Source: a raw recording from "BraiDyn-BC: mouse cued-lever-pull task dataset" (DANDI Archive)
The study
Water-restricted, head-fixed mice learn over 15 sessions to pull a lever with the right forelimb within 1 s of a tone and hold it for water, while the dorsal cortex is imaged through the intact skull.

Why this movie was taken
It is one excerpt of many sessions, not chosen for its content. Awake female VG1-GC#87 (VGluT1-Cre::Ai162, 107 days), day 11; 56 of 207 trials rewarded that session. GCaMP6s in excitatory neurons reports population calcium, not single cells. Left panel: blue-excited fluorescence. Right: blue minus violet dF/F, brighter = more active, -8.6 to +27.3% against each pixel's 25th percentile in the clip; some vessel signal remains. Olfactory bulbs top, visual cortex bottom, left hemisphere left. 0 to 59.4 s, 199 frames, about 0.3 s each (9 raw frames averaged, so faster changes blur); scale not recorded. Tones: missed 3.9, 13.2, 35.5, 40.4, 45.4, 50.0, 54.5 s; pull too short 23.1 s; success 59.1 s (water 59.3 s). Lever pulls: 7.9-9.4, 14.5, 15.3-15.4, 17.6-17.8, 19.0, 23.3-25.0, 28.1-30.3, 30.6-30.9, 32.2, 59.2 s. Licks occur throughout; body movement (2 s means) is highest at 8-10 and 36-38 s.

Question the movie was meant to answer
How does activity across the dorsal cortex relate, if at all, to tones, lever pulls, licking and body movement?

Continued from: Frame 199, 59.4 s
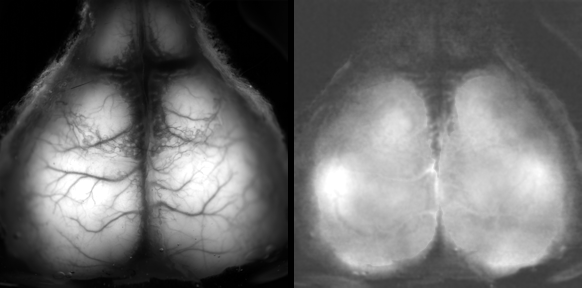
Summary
Excitatory neurons across both hemispheres cycle between opposed regional states, probably through corticocortical, thalamic and arousal coupling. Troughs recur at irregular intervals, mostly 2-6 s (for example 5.1, 7.5, 11.1, 16.8, 26.1, 39.0, 51.0 s). Recovery often starts in frontal motor and lateral, probably whisker, cortex; retrosplenial and visual cortex follow, and parietal limb areas lag (26.4-27.6, 51.6-53.1, 57.6-58.8 s). A broad rise then commonly narrows to paired parietal bands, probably limb and trunk cortex, as frontal activity fades (9.0-9.6, 24.0-24.6, 36.0-36.3 s), before both hemispheres fall. The parietal phase goes with body movement, whereas front-led recovery can run while the mouse is almost still (26-28 s). The cycle is variable: at 48.9 s re-engagement is weak and fails. The rewarded pull at 59.2 s falls on an already rising cortex. Slow GCaMP6s decay, a lower-quartile reference and residual blood signal shape the falls.

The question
Licking and body movement relate most clearly. All 16 lick bouts meet a rising or active cortex: mean change is about 10% at lick onset against 5% at shifted times, and the same holds in two other sessions of this mouse, though not clearly in another mouse. Activity often starts before the lick (2.4, 17.1, 34.8, 44.4, 51.6 s), so it is not only feedback. Rises without a lick exist but are mostly weaker (6.0, 22.2, 39.9, 48.9 s). Parietal limb activity tracks 2 s body movement closely (rank correlation 0.84), frontal motor cortex only weakly; three other awake clips show the same strong parietal link. Pulls seem to matter mainly through licking and movement that come with them: lick-free pulls at 14.5, 15.3 and 32.2 s bring little. In other lever-pulling mice, licking and paw movements are also highly correlated with pulls (PMC9671502). Tones show no consistent effect: three missed tones are followed within 0.3 s by licks and a rise (13.2, 40.4, 54.5 s), while those without licks (3.9, 50.0 s) bring no clear rise. With one success, tone, pull and reward remain inseparable, and all of this is correlation.

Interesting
First, front-led recovery often precedes a lick by about 0.5-2 s (17.1, 26.4, 43.8, 51.6, 58.2 s), but sometimes none follows soon (5.7, 21.6 s). It could be a network state that favours action, or whisking: in an anaesthetised mouse, whisker stimulation engages similar frontomedial and lateral areas while sparing limb cortex. I am fairly confident of the order, less of its meaning. Whisker and pupil video would test it; silencing frontal cortex would test whether it leads causally.

Second, the olfactory bulbs rise with the parietal bands, about 0.3 s later (correlation 0.8; 12.9-14.7, 18.6-20.1, 36.9 s), and also follow body movement. Sniffing may be coupled to movement or arousal. Confidence is good for the association, low for the cause; nasal airflow recording and brief naris occlusion could test it.

Third, the sinus and veins flash during some lick bouts (8.4, 12.3, 23.7, 28.5, 30.9, 59.4 s), including one without a pull, but not with lick-free pulls or the vigorous movement at 36-38 s. The vessels do not visibly shift, so blood volume or oxygenation is likelier than sideways brain motion; straining while licking is a guess. Separate violet traces, abdominal EMG and a calcium-insensitive fluorophore could distinguish these.

